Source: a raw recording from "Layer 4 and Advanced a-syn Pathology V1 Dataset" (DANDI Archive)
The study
Alpha-synuclein preformed fibrils, which seed Lewy-like aggregates, were injected into mouse primary visual cortex (V1). Neuronal calcium was then imaged in vivo, in layer 4 at 3-6 months and in Thy1-jRGECO1a mice at an advanced stage (11-13 months).

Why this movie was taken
It is one of many runs in that collection, not chosen for its content. Live Thy1-jRGECO1a mouse 1235, V1, 12 months after injection; fibrils or control is not stated. The run is labelled DG, read as drifting gratings; stimulus times are not stored. Two-photon imaging of jRGECO1a, a red calcium indicator in excitatory neurons that brightens when they fire; it does not label aggregates. Left: fluorescence, fixed contrast. Right: dF/F in the same field against each pixel's 30th percentile in this clip, black 0% to white +35%; fine speckle is noise, embossed edges are tissue motion. Raw frames 548-1147 of 1500, taken at 10 Hz, 4 averaged per frame: 150 frames, 0.4 s apart, 0-59.6 s on the clip's clock. Frames were rigidly aligned and smoothed in space and time, so brief events are blurred. Bleaching is not corrected. Scale not recorded; the picture may be rotated or mirrored.

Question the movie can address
Which structures, if any, change in jRGECO1a brightness during this run, when, and are changes local or field-wide?

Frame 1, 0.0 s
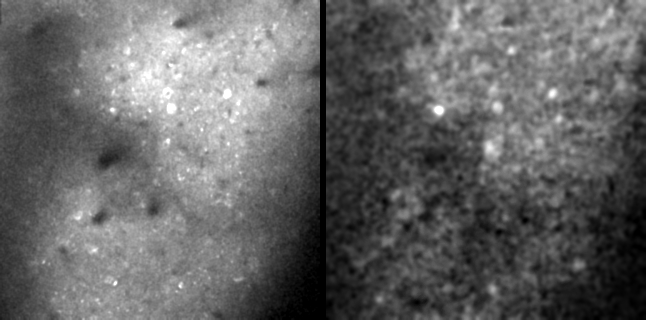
The tissue is primary visual cortex of a living mouse, where excitatory neurons carry jRGECO1a, a sensor that brightens when spikes open voltage-gated channels and calcium enters. Their intermingled dendrites and axons (neuropil) probably supply most of the diffuse glow. Round or ring-shaped bright profiles are probably cell bodies, with the sensor excluded from the nucleus in the rings. Smaller puncta could be processes cut across, sensor stored in lysosomes (known in Thy1-jRGECO1a mice, PMC6181368) or age-related autofluorescence, so resting brightness alone does not mean firing. The dark, blurred gaps are probably blood vessels or their shadows.

Gratings normally drive V1 neurons selectively by orientation and direction, so activity should be sparse and cell-specific. A year after injection, the run can show which neurons still signal and whether together, but not whether aggregates are present.

At the start, a few neuronal structures already sit above their own baseline: one compact spot is strongest, two bright round profiles, probably somata, are raised, and a more diffuse patch may be neuropil or an out-of-focus cell. The neuropil in the same half is clearly elevated, about 17% above baseline against about 8% in the other half. A difference this regional suggests shared activity, though unbleached sensor early in the clip could add a uniform part. Whether a stimulus is on is unknown.

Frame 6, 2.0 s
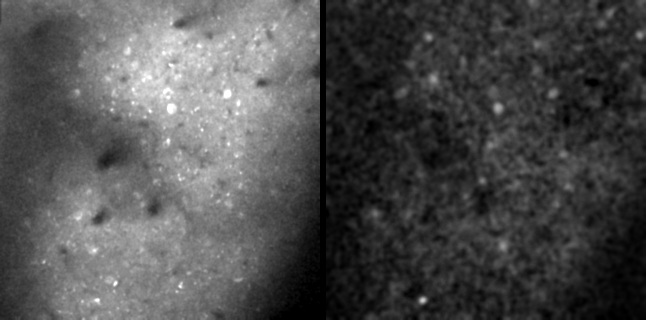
A group of neurons and the neuropil around them complete a shared burst of calcium entry that was already under way when the clip began. Neuropil in the half holding the two round profiles peaked at 0.4 s, about 18% above baseline, and had halved by 1.6 s. That quick fall in one half argues against my earlier bleaching explanation. The burst was regional: much of the rest stayed near 8%, apart from a few sites such as one distant compact spot that peaked at 0.4-0.8 s.

Members differed in timing. The compact spot active at the start faded after 0.4 s as a neighbouring one stayed strong through 0.8 s. The two round somata declined more slowly and remain raised at 2.0 s. Somatic jRGECO1a in Thy1 mice halves within about 0.2 s after a response (PMC6181368), so such a slow decline probably means continued firing more than slow clearance. These differing time courses make a focus shift alone unlikely. A separate spot in the quiet half is bright at 2.0 s, after the burst ended. Synchronous synaptic input, visual or spontaneous, could drive such a burst.

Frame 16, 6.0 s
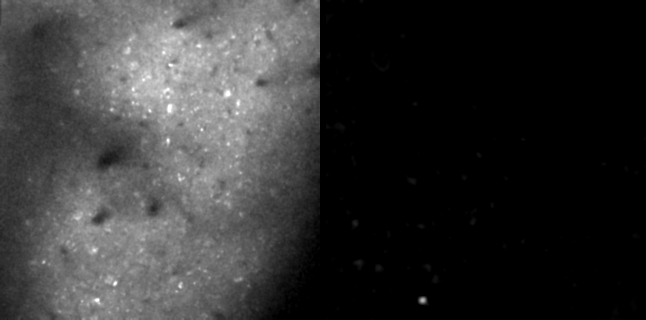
A second group of neurons, in the half that was mostly quiet during the first burst, now fires together. Its neuropil is already slightly raised at 2.8-3.2 s, while the first group's half sinks toward baseline. At 4.0 s jRGECO1a brightens strongly there, in several compact structures and the neuropil between them. Calcium has partly drained by 4.8 s and to about half its peak by 5.2 s, as weak activity spreads more evenly. Separate local populations therefore take turns, as different visual inputs or spontaneous cortical activity could make them do.

By 6.0 s nearly the whole field is at or below baseline, having lost about 11% of its signal since 5.2 s. This is a shallow trough, about 5% under baseline, rather than silence. The puncta and a ring-shaped soma stay sharp and in place, so the tissue has probably kept its plane; the round somata look smaller because their fainter part dims with the neuropil around them. Waning shared input fits, although slight uniform dimming cannot be excluded. One small spot, also bright at 2.0 s but not at 2.8 s, stands out again while everything else is low, so it may follow a different rhythm from the neuropil.

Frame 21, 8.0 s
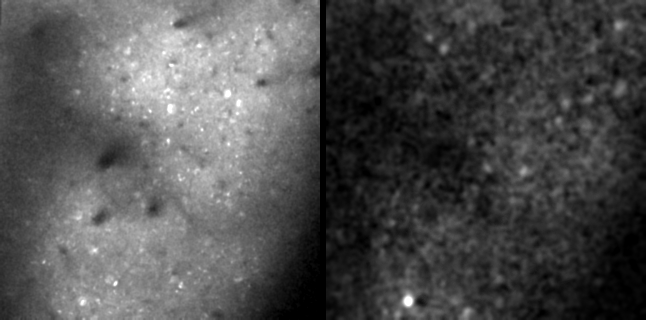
Shared signal returns across the tissue, and one neuron in the second group's half starts firing on top of it. After the trough at 6.4 s, neuropil climbs gradually through 7.2 s to 8.0 s, over more than a second, with the round somata filling out again as their surroundings brighten. Landmarks keep their positions and sharpness throughout, so rising input explains the recovery better than refocusing.

The small spot bright at 6.0 s fades by 6.8 s and ends up below its baseline, while a larger structure beside it brightens from 7.2 s and stays strong through 8.0 s. In raw fluorescence the newcomer is a filled round profile, so it is probably a cell body firing; a very local shift could still help to swap the two.

From 7.2 to 8.0 s the neuropil beside the round somata rises gradually and as much as anywhere. Small spots within it peak at different times: two stand out at 7.6 s, while others emerge only at 8.0 s. That staggering suggests modest, loosely coordinated calcium entry, well below the earlier bursts.

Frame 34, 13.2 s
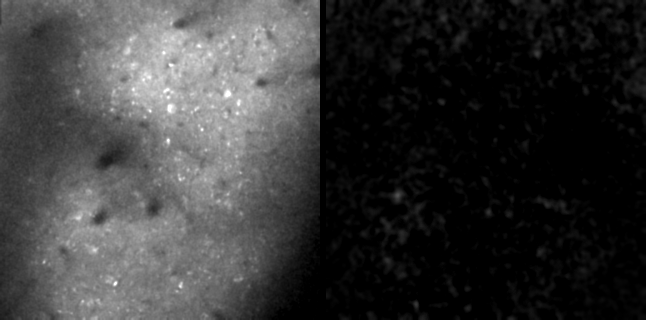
Calcium rises broadly through the neuropil, then activity narrows to a few isolated structures. At 8.8 s jRGECO1a is raised by about 10% in both groups' territories with few structures standing out, suggesting widespread, loosely synchronous input. By 9.6 s this has mostly drained, equally in both halves and furthest on the flank beside the round somata, and the strong cell from 8.0 s has faded.

At 10.4 s one compact structure beside a round soma brightens sharply while its surroundings stay low, and it is gone by 11.6 s. That isolation favours a brief, cell-specific calcium transient. Around 11.2 s the cell that fired at 8.0 s brightens again, about 3 s after its first burst, as the first group's neuropil recovers modestly. A separate spot in the same half as that cell brightens by 11.6 s, persists to 12.4 s and is nearly gone at 13.2 s.

By then most of the field is at or below baseline. The round somata and nearby puncta remain recognisable and sharp, so reduced shared input is the simplest reading.

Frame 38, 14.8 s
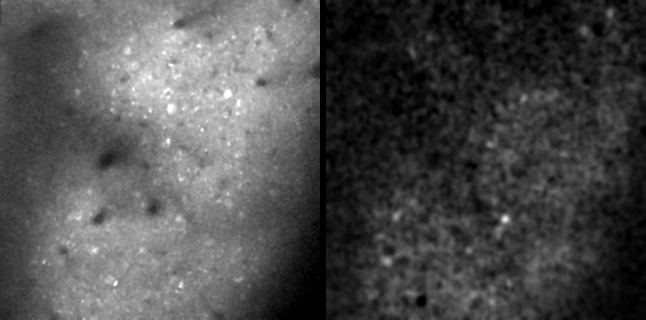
Shared signal sinks through a second field-wide trough and recovers abruptly, with one probable cell transient on top. Almost everything is at or below baseline at 14.0 s, about 6% under it, and, apart from a few spots, at 14.4 s; signal then returns across most of the field within one 0.4 s step. The ring-shaped soma and the small puncta stay sharp through the trough, and the round somata look fuller at 14.8 s only in step with the neuropil around them. Waning and returning shared input therefore explain it better than tissue moving out of focus, although a small uniform dimming is hard to exclude.

The return is uneven: neuropil rises more in the second group's half and along one flank than beyond the first group's somata, which favours regional synaptic input. One compact structure in or near the second group's territory, possibly a soma, is already faintly raised at 14.4 s and becomes the strongest at 14.8 s. Its lead over its surroundings favours firing.

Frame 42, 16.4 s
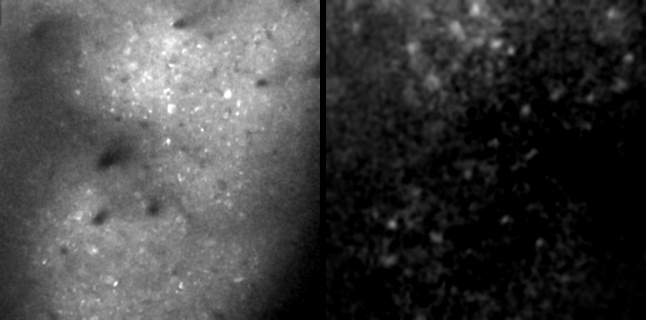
The second group's neuropil completes a shared calcium rise, and activity then shifts to cells beyond the first group's round somata. At 15.2 s jRGECO1a brightens across most of the field, most strongly in the second group's half, where it reaches about 13%, and this drains over the next 0.8 s. The compact structure from 14.8 s stays bright, with a short extension beside it that may be a process, then both fade sharply by 15.6 s, as a brief transient would.

Beyond the round somata, one spot is raised by 15.2 s and a neighbour flares at 15.6 s. Both weaken as several others there brighten by 16.4 s, suggesting staggered firing within a local population.

Meanwhile the opposite flank drains fastest, to about 2% at 16.0 s and near baseline at 16.4 s. With the somata still recognisable, loss of shared input is the likelier reason, though a slight tilt could also darken one side and brighten the other.

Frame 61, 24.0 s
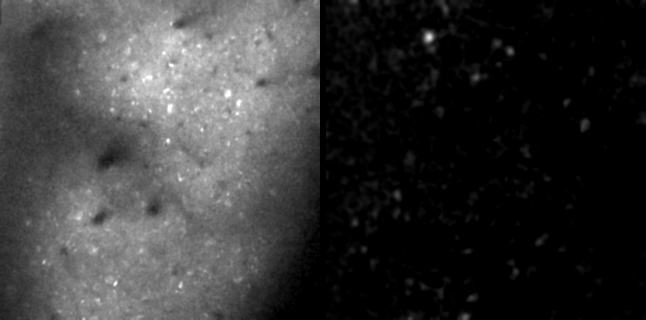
The second group's neuropil leads the first of two weak rises, separated and bracketed by field-wide troughs. The staggered spots beyond the first group's round somata are gone by 17.6 s, when nearly everything is at or below baseline while the somata stay in focus, so lost shared input is plausible. By 18.8 s jRGECO1a is raised broadly, most in the second group's half, and at 20.0 s that half stays raised while the first group's sinks below baseline. This asymmetry favours regional synaptic input, though tilt could mimic it. At 20.4-20.8 s the field is again almost entirely at or below baseline; a second, more even rise follows by 21.6 s, with two compact structures standing out in the first group's half. Both have faded by 22.8 s, as brief transients would. The second-group spot from 11.6 s brightens again around 23 s.

The low at 24.0 s is shallow, about 2% under baseline. One round profile beyond the somata, faintly raised since 18.8 s, is now strongest and also visible in raw fluorescence. Its steady climb from 23.6 s while the field is low favours firing, probably in a cell that was weakly active before.

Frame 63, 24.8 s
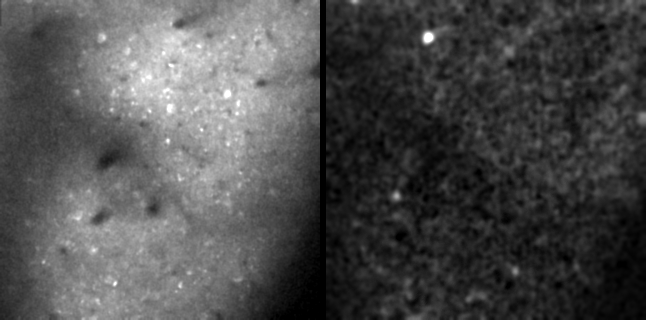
One neuron beyond the first group's somata is probably firing strongly. Its round profile keeps brightening through 24.4 and 24.8 s, becoming by far the strongest signal in the field, and a faint thin extension appears beside it at 24.8 s. This could be a dendrite sharing the calcium rise, as back-propagating spikes can produce in other neurons. The cell outpaced its surroundings both while the field was low and now as it brightens, which neither a focus change nor field-wide brightening would do.

Neuropil signal returns almost everywhere in two steps, and several spots that stood out during the low fade or merge into their surroundings. The neuropil rises most on the flank beside the first group's somata and around them, about 7% against 5% in the second group's half, so modest regional synaptic input probably contributes, though tilt could do the same. In the second group's half, two small spots also stand out, weakly enough that firing is uncertain.

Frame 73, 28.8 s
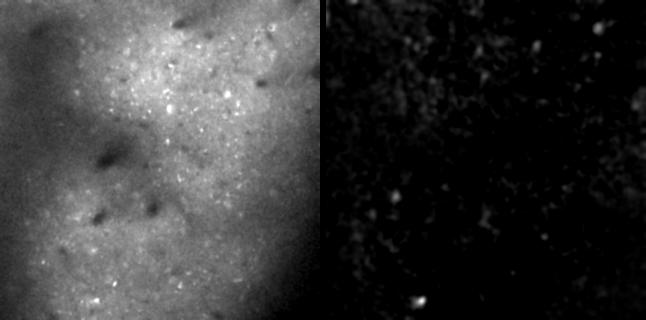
The strongly firing neuron beyond the first group's somata tapers off as activity passes to a few scattered structures. Its jRGECO1a signal is much weaker by 25.6 s, faint at 26.8 s and nearly lost by 27.6 s, while its thin extension has gone by 25.6 s. In Thy1-jRGECO1a mice this sensor halves within about 0.2 s (PMC6181368), so even allowing for smoothing, a decline lasting over 2 s suggests spiking that dwindles rather than clearance after one burst.

In the second group's half, an elongated patch brightens only around 25.6-26.0 s. A compact spot there, bright by 25.6 s, persists to 28.8 s as its surroundings sink, and a weaker one that stood out at 24.8 s also stays raised. Two neighbouring spots on the flank beside the first group's somata flare together at 26.8 s, then weaken.

Neuropil falls first in the second group's half, then almost everywhere by 27.6 s, with a partial return at 28.0 s. Fading input fits the early regional fall. Over the same seconds the fine texture of the field loses some contrast although its overall brightness barely falls, so slow focus drift is possible here and could have brought the two sustained spots into view; firing is the alternative.

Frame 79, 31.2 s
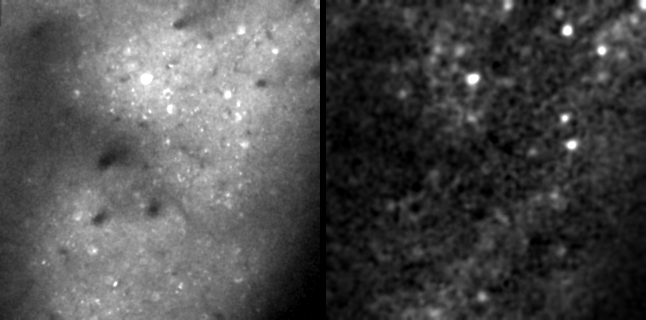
A set of scattered neurons near and beyond the first group's round somata is probably firing together, after a brief shared neuropil rise. That rise built through 29.2-29.6 s, strongest beyond and beside the somata, and had collapsed by 30.4 s, to about 3% under baseline. The round somata stay in focus in this low, so falling input is plausible.

During the low, a few compact structures beyond the somata are already brightening faintly. By 30.8 s others join them, and by 31.2 s about five stand far above their surroundings as the neuropil recovers. The largest is a round profile beside the somata, probably a cell body, inconspicuous until it appears at 30.8 s. The staggered start before field-wide recovery favours spiking in separate cells, perhaps with shared tuning.

Meanwhile the second group's long-lasting spot fades from 30.0 s and is lost by 31.2 s, even in raw fluorescence. The whole field also shifts sideways by a fraction of a cell at about this time. The spot may have stopped firing, but a small change of plane accompanying that shift could remove it and bring other cells into view.

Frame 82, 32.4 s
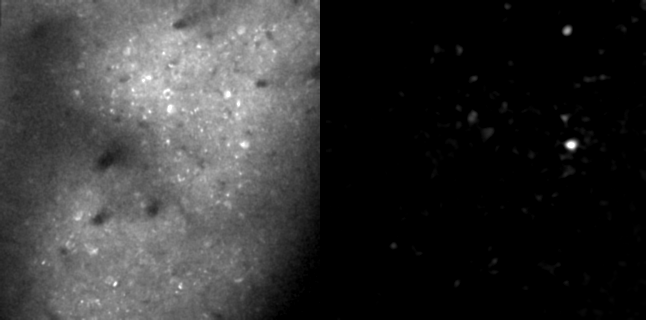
The five co-active structures separate, one sustaining its calcium rise while the others drain. At 31.6 s a broad neuropil rise joins them, probably shared synaptic input. The lower spot of the close pair on the far side of the round somata enlarges, with a faint thin extension beside it, plausibly a dendrite sharing calcium with its cell body. It remains strong through 32.4 s, which suggests continued firing, since this sensor clears within a fraction of a second in this mouse line (PMC6181368).

The round profile beside the somata weakens by 32.0 s and is nearly lost by 32.4 s, even in raw fluorescence. The other three fade to differing degrees, one still moderately raised at 32.4 s. These unequal decays strengthen the case for separate cells spiking over a plane change alone.

Neuropil partly drains by 32.0 s, more in the second group's half, as waning input would do. It then drops about 7% within the next 0.4 s, to about 4% under baseline. The sensor is fast enough to follow such a fall, and the somata and puncta stay sharp, so an abrupt end to shared input fits; slight uniform dimming cannot be excluded.

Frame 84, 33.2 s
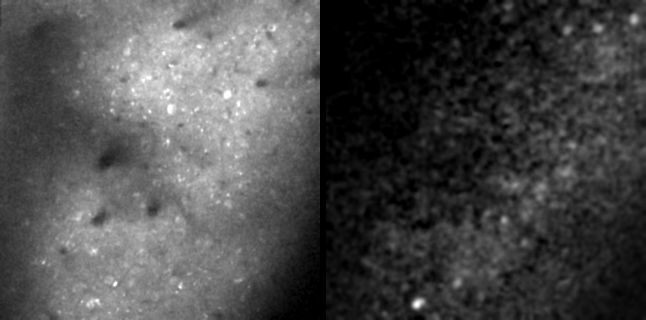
The last strongly active neuron beyond the first group's round somata stops firing as neuropil activity returns and a structure in the second group's half takes over. Its jRGECO1a signal is much weaker by 32.8 s and almost lost, even in raw fluorescence, by 33.2 s. Because it falls while its surroundings recover, the end of a burst is more likely than field-wide dimming.

The neuropil recovers first beyond the somata at 32.8 s, then across both groups' territories at 33.2 s, leaving the opposite flank near baseline. Such a regional return suggests spreading synaptic input, although a tilt of the tissue could also leave one side dark.

In the second group's half, a compact structure is faintly raised at 32.8 s, before the neuropil around it recovers, and is the strongest by 33.2 s, favouring a cell-specific transient. It lies beside, rather than on, the spot that persisted there until 30.4 s. Near the far edge of the first group's half, one persistent spot weakens as two neighbours emerge, too modestly to separate firing from a small shift.

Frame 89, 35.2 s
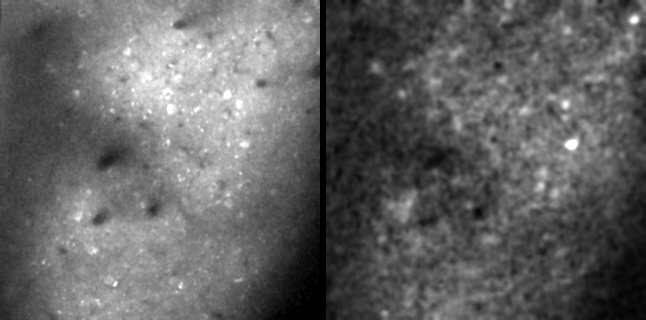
The neuron that fired from 31.2 to 32.4 s, the lower of the close pair beside the first group's round somata, fires again as shared signal rises. Its jRGECO1a signal is absent at 34.4 s, compact at 34.8 s, and by 35.2 s larger and the strongest in the field, at the same site and also plain in raw fluorescence. Its partner in the pair, a neighbouring round profile, rises more modestly near it, as does another above. The second burst comes about 4 s after the first.

Before this, the second group's active structure held through 33.6 s, then weakened and was nearly lost by 34.4 s. A spot near the far edge of the first group's half peaked at 33.6-34.0 s, while the neuropil was draining, which favours a separate transient.

Neuropil then recovers in two steps across both territories and even the opposite flank, reaching about 14% around the firing cell and about 6% on that flank, with a diffuse patch standing out in the second group's half. A graded rise like this favours broad synaptic input over refocusing.

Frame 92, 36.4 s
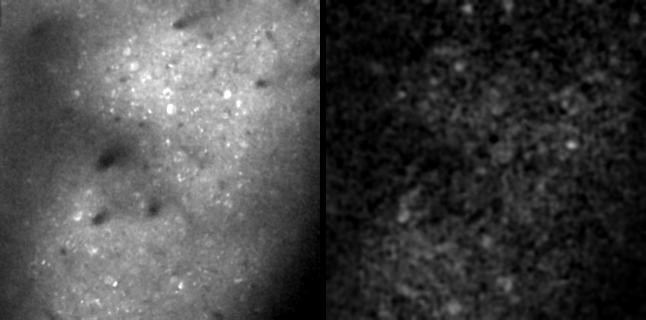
The strongly firing neuron beside the first group's round somata reaches its peak within a shared neuropil rise, then its calcium drains. At 35.6 s jRGECO1a stays intense in this cell, with a short pointed extension that may be a dendrite, while the neuropil around it brightens by about 16%, more than twice as much as the opposite flank. One member of a nearby faint cluster flares at the same moment though its neighbours do not, favouring a cell-specific transient within common, probably synaptic, input. The neighbouring round profile, by contrast, is already fading.

By 36.0 s both active structures have shrunk and the neuropil has partly drained; by 36.4 s the main cell is faint and the other nearly lost. This stepwise decline, shared by the neuropil, fits input and spiking that wane together, since sensor clearance alone would be quicker. The somata stay in focus and the second group's half keeps slightly more signal than the rest. There the diffuse patch narrows into a small elongated structure that outlasts its surroundings.

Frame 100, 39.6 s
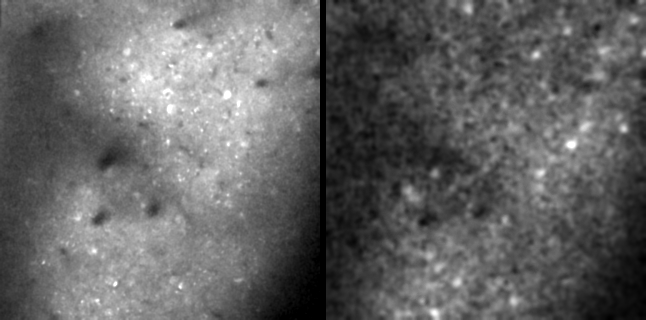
The neuron beside the first group's round somata fires for a third time, with several neighbours inside a strong shared neuropil rise. Its signal, nearly lost by 36.8-37.6 s, returns by 39.2 s and is among the strongest in the field at 39.6 s, at the same site as at 32 and 35.6 s. The bursts are therefore about 4 s apart, as a repeating visual stimulus or a slow internal rhythm could make them. Structures on either side of it and one farther out stand out only at 39.6 s, while another near the far edge is already bright at 39.2 s. This staggering favours separate calcium transients.

The neuropil brightens by 13-15% in both groups' territories but only about 6% on the opposite flank. That gradient argues against a uniform lighting change and suggests broad synaptic input.

Before this, signal partly returned at 37.6 s, then fell everywhere by 38.4 s to about 10% below baseline, the deepest low so far. Puncta stay sharp, so loss of focus is unlikely. All regions fall by nearly the same fraction, so a pause in shared input and uniform dimming cannot be told apart.

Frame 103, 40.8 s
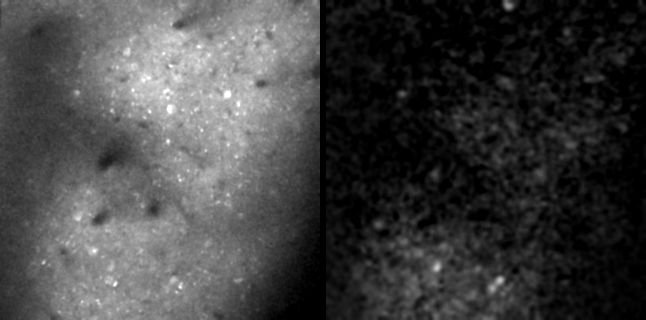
The shared calcium rise drains and activity passes to neurons in the second group's half. The main neuron beside the round somata holds its strong jRGECO1a signal through 40.0 s, weakens by 40.4 s and is almost lost by 40.8 s, as after its previous burst. Its neighbours fade too, while an elongated structure nearer the somata, possibly a process or an out-of-focus cell, brightens only at 40.0 s and is gone by 40.8 s. These offsets support separate transients within common input.

In the second group's half, a compact structure emerges at 40.0 s, enlarges at 40.4 s and outlasts the decline, with a rounded profile also visible in raw fluorescence, so it is probably a cell body firing. A second spot there behaves similarly.

Neuropil falls first near the far edge of the first group's half, and the second group's territory stays highest. Waning regional input fits this, and the somata remain full, but the steep last drop could include a tilt or slight focus shift.

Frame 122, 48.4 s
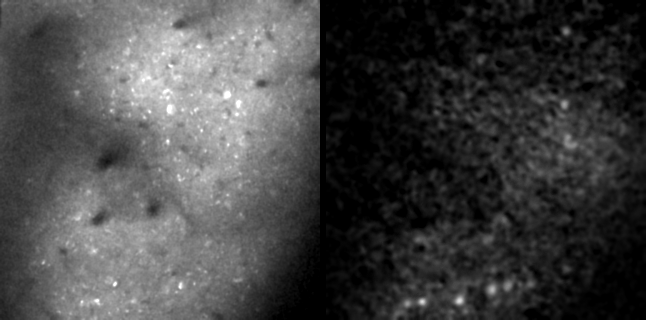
A string of structures in the second group's half probably becomes co-active as a shared neuropil rise drains. At 47.2 s jRGECO1a is raised across most of the field and only one spot stands out near that half's far edge; by 48.4 s about five do, in a rough row, while neuropil falls unevenly. Some coincide with puncta already visible in raw fluorescence, so they may be several cells or cut segments of one process.

In the first group's half, the neuron beside the round somata that fired near 32, 35.6 and 40 s fires again, peaking at 43.6 s within a broader neuropil rise. It is a faint trace by 44.8 s, then weakly raised at 48.4 s as a hooked profile, with a second spot nearby. Each burst thus follows the last by about 4 s, and they weaken after 43.6 s. Such regularity favours a recurring drive, perhaps a stimulus cycle, though stimulus times are unknown. Another spot at that half's far edge flares around 43.6-44 s.

Field-wide troughs at 42.0 and 46.0 s, about 5-7% under baseline, fall between these rises. The somata remain recognisable and sharp, so pauses in the same recurring input are plausible, although uniform dimming could contribute.

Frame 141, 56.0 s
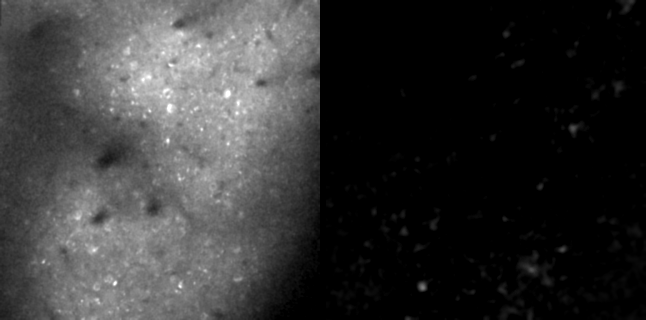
A cluster of neurons around the first group's round somata probably becomes co-active as the second group's row of structures falls quiet. The row is almost gone by 49.6 s, though a close pair nearer the centre flares there. At 50.0 s the neuron that dominated at 24.8 s brightens again beyond the somata. By 50.8 s several compact structures near the somata stand well above the raised neuropil, suggesting spiking in separate cells within shared synaptic input. The strongest, faint at 49.6 s, is also plain in raw fluorescence; it is the round profile that fired at 31.2 s, responding again after about 19 s. It weakens by 52.0 s and is lost by 53.6 s.

The members separate in time. One neighbour is bright at 50.8 and 52.0 s, indistinct during the low at 53.6 s, and bright again at 54.8 s, so it may fire repeatedly. Farther out, one spot is strong only around 52.0 s, and another, one of the five active at 31.2 s, stands out at 53.6 s.

The near-total low at 55.6-56.0 s is shallow, 3-5% under baseline, with landmarks still sharp, so waning input fits better than focus drift. A ring-shaped second-group profile that newly stands out then may be a cell starting to fire.

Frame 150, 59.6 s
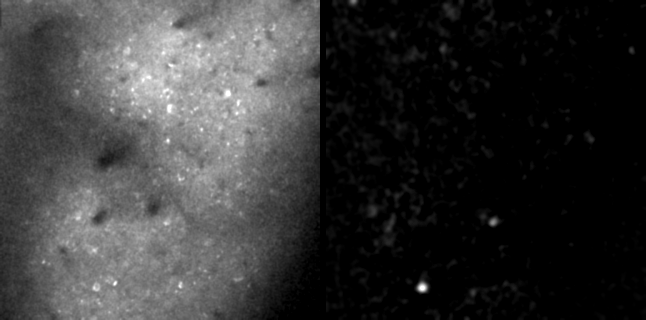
A neuron in the second group's half probably ends the run firing, after a brief shared neuropil rise has drained. By 56.8 s jRGECO1a is raised weakly across almost the whole field, with scattered compact structures standing out in both territories. It falls in steps through 57.2 and 57.6 s to a near-total low at 58.4 s, about 5% under baseline. Widespread synaptic input that comes and goes fits, with the sensor following quickly.

The ring-shaped second-group profile from 56.0 s stays raised at 56.8 s, fades to nothing by 58.4 s, then returns at 59.2 s and is strongest at 59.6 s, about 3 s after its first peak, and is plain in raw fluorescence. Its persistence through one recovery and its lead over its surroundings favour repeated firing of a cell body. A second structure nearer the field's centre, one of the pair that flared at 49.6 s, brightens with it at 59.6 s. Neuropil recovers only weakly, mainly on one flank and in the second group's half.

